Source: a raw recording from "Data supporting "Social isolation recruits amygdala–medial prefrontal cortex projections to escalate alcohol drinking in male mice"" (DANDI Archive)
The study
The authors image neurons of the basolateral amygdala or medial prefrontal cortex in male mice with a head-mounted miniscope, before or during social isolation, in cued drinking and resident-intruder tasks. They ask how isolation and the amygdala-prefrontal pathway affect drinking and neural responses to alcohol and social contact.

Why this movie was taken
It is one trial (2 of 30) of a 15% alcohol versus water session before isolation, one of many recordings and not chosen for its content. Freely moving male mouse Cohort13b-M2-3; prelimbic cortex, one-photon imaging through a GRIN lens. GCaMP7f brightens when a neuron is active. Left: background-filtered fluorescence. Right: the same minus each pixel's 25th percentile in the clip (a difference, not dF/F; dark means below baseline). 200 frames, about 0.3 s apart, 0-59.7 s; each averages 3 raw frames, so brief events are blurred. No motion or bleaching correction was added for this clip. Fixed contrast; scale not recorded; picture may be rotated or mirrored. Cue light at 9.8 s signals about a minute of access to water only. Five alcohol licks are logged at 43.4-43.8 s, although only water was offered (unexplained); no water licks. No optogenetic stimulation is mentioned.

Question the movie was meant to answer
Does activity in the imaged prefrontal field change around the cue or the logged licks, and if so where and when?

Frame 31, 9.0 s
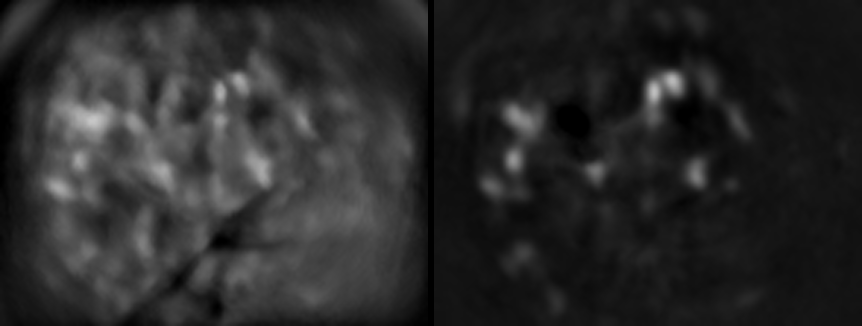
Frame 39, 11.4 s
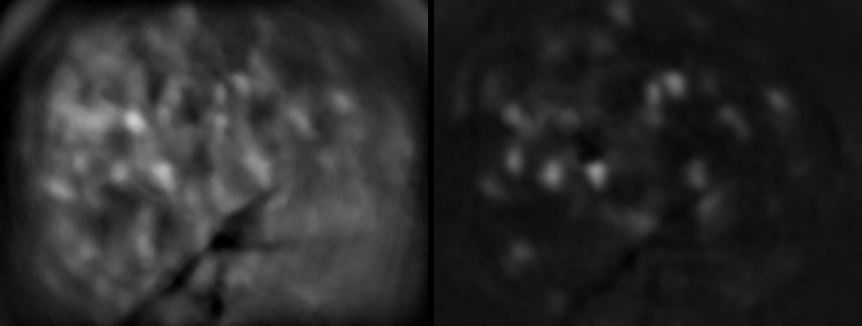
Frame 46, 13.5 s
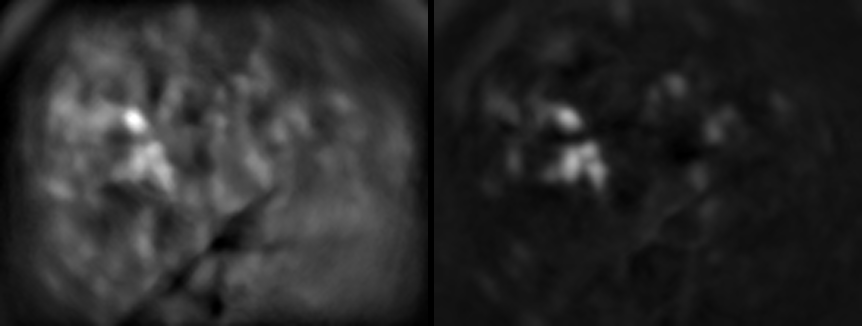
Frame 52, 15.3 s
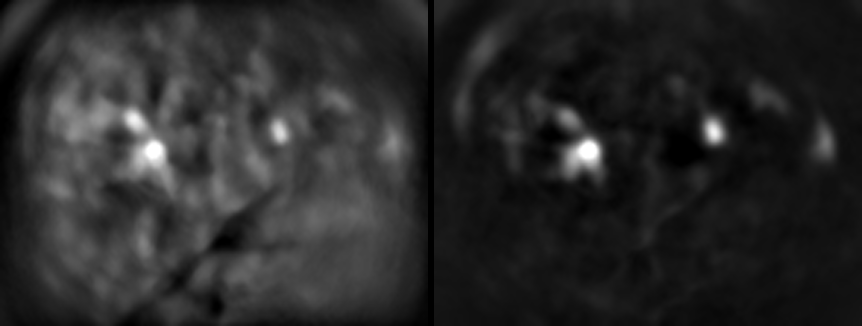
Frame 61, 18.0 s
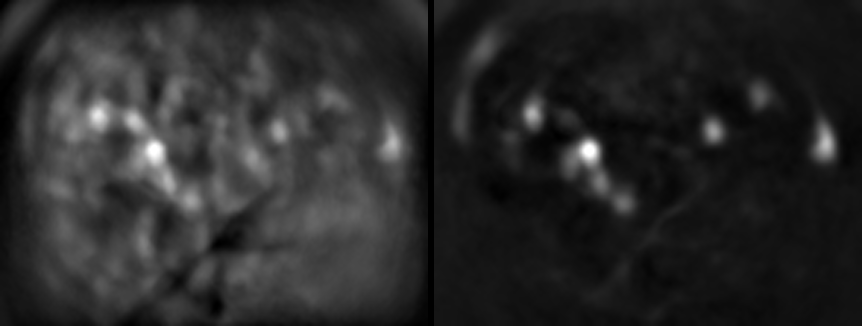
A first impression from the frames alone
The local group active around the cue appears to be recruited again in the same order about 20 s later, with no cue. Seen: in the first episode the triangular cell is active by 9.0 s, the round cell from 9.6 s, the oval cell from about 10 s, and the chain neuron from 12.6 s, saturating at 14.4 s. In the second, the triangular cell brightens at 28.8-30.6 s, a small cell at the round cell's place is faint at 31.2 s, the oval cell emerges at 32.1-32.4 s, and the chain neuron saturates at about 33.6 s. The notes treated the small cell of 33 s as new and compared only the oval and chain cells. Exceptions: the chain neuron already rises modestly at 29.7 s, and the oval cell's 46.5 s episode lacks the other three. Inference: the changes that best fit a cue response may be one run of a spontaneous seconds-long local motif. With four hand-picked cells and two runs, chance is a serious alternative.

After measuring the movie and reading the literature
Cells fire together twice, not in one order
Three of four neighbouring prefrontal neurons that brightened around a drinking cue brightened together again about 20 seconds later with no cue, but in a different order, while the fourth had stayed active throughout.

The first reader proposed that four neighbouring prelimbic neurons, active around the cue light, fire again about 20 s later in the same order with no cue. Three of the four come back; the order does not. The decisive test, order across all 30 trials, could not be run, because one trial is available.

What is seen. Brightness-increase maps match between episodes for the round and oval cells (r about 0.9) and less cleanly for the chain cell (0.65-0.76), so these are probably the same cells. Motion is too small to matter. The round cell rises first, the oval second and the chain third in the first episode; in the second it is oval, chain, round. This held in 12 of 12 combinations of region size, surround subtraction and threshold. The oval's early rise at about 29 s is a compact spot on that cell, and it leads the round by 1.1-1.3 s, about four frames, too long for frame averaging to create. After a pause the three rise again as oval, round, chain. The triangular cell, supposed to lead, is raised from about 7.5 to 34 s; its bump at 28.5 s would fit the claim, but it has many such bumps. One neighbour joins only the first episode and another only the second.

Could chance give the reported order? Scattering the onsets within the second episode lets it be found in 21% of draws. Lag agreement is ordinary (P=0.49; the test catches 64% of implanted repeats). In this movie 2 of 238 local groups of four repeat in order, against about 1 expected.

What speaks against me. Before allowing for selection by eye, a same-order repeat of these four has P=0.005, and their joint return P=0.011. Local groups of four return together in 19 of 238 cases against 4.2 expected (P=0.024), though groups share cells and light. Same-order counts exceed the jittered mean in 5 of 6 movies, nominally significantly in one (P=0.03, uncorrected). A loose unordered assembly is therefore possible.

Untested: the cause. Shared input, shared behaviour and residual crosstalk cannot be separated here. Onsets do not peak at the cue, so this trial supports neither a cue response nor a spontaneous motif replacing it. In the same mouse's sucrose trial the four locations show no joint episode, though two matches are uncertain.

The passages I read of the source paper report averages, not single-trial sequences. Reproducible mPFC temporal structure across task trials is published (PMC13540613). Nothing established here adds to it, and the ordered-motif claim should be dropped.

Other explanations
A. Loose local assembly, re-recruited together without fixed order. About 20%. For: co-recruitment excess above; all three cells pause and rise again within about 1.5 s in episode 2. Against: re-recruited quads are not in excess in the other 5 movies (P=0.12-0.78); membership changes; the similarity of these two windows (0.48, shifted 95% point 0.44) is not the movie's best (0.72, at 8.4 and 50.4 s, P=0.01). Shared movement or behaviour is untested: no behaviour video.
B. Ordered spontaneous motif (the first reader). About 3%. For: same cells; a triangular bump at 28.5 s and one choice of rises fit; chain is last in episode 1 and in the second rise; P=0.005 before allowing for selection. Against: round is last, not first, among first onsets in episode 2 (12 of 12 settings).
C. Episode 1 cue-driven, episode 2 unrelated. About 2% as sole cause. Against: onset counts do not peak at the cue (20 at 3-6 s, 15 at 9-12 s); triangular and round begin before 9.8 s. One trial cannot decide.
D. Motion, saturation, averaging or projection as main cause: unlikely. Motion at most 0.6 px; saturation hides the chain's peak, not its onset. Averaging 3 raw frames (0.3 s) cannot make the 1.1-1.3 s oval-to-round lead (about 4 frames), but leaves the 1-2 frame gaps of the second rise unsure. One-photon overlap and the stored band-pass filter can inflate co-activation; it inflates the triangular trace near 30 s.

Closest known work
PMC13540613 (opened, passages), the nearest: one-photon mPFC imaging in mice, sequence-like activity reproducible across trials of a choice task. Same: region and method. Differs: many trials, population phase decoding, task-locked, not a spontaneous repeat in four neighbours. Nothing established here is left as new beside it.
PMC8186908 (opened, passages): says stimuli evoke ensembles that recapitulate stereotyped spontaneous patterns, citing earlier work. Same: the first reader's idea. Differs: auditory thalamocortical system.
PMC3689151 (abstract only): repeated spontaneous spike sequences in hippocampal CA3 ex vivo; differs in area, preparation and time scale.
PMC8376248 (abstract only): coactive spontaneous and evoked ensembles stable for weeks in visual cortex; nearest to rival A.

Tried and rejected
The test the claim really needs, order across all 30 trials, cannot be run: only one trial of this session is available. Deconvolved CNMF-E traces were replaced by a simple local factorisation with truncated borders.
Motion as the cause: rejected; a 3 px test shift was recovered as 2.75. First motion script failed on a library argument and was rerun.
Different cells at the same place: rejected for round and oval; chain less clean.
Oval onset of 31.8 s from my detector: not trusted, because it skips the earlier smaller rise, clear in raw traces and maps.
Early oval rise as neighbour spill-over or filter rebound: rejected, compact spot on the oval.
Quad counts have little power for one repeated quad; order counts allow ties, which crosstalk can inflate. The P=0.03 in rec_16131728 (half its quads sampled) is one of six and was not pursued.
Best window match (8.4 and 50.4 s, P=0.01): not the claimed pair, not pursued.
Sucrose-trial matching: field aligns, but the nearest source is 13.6 px from the chain and 7.9 px from the round.

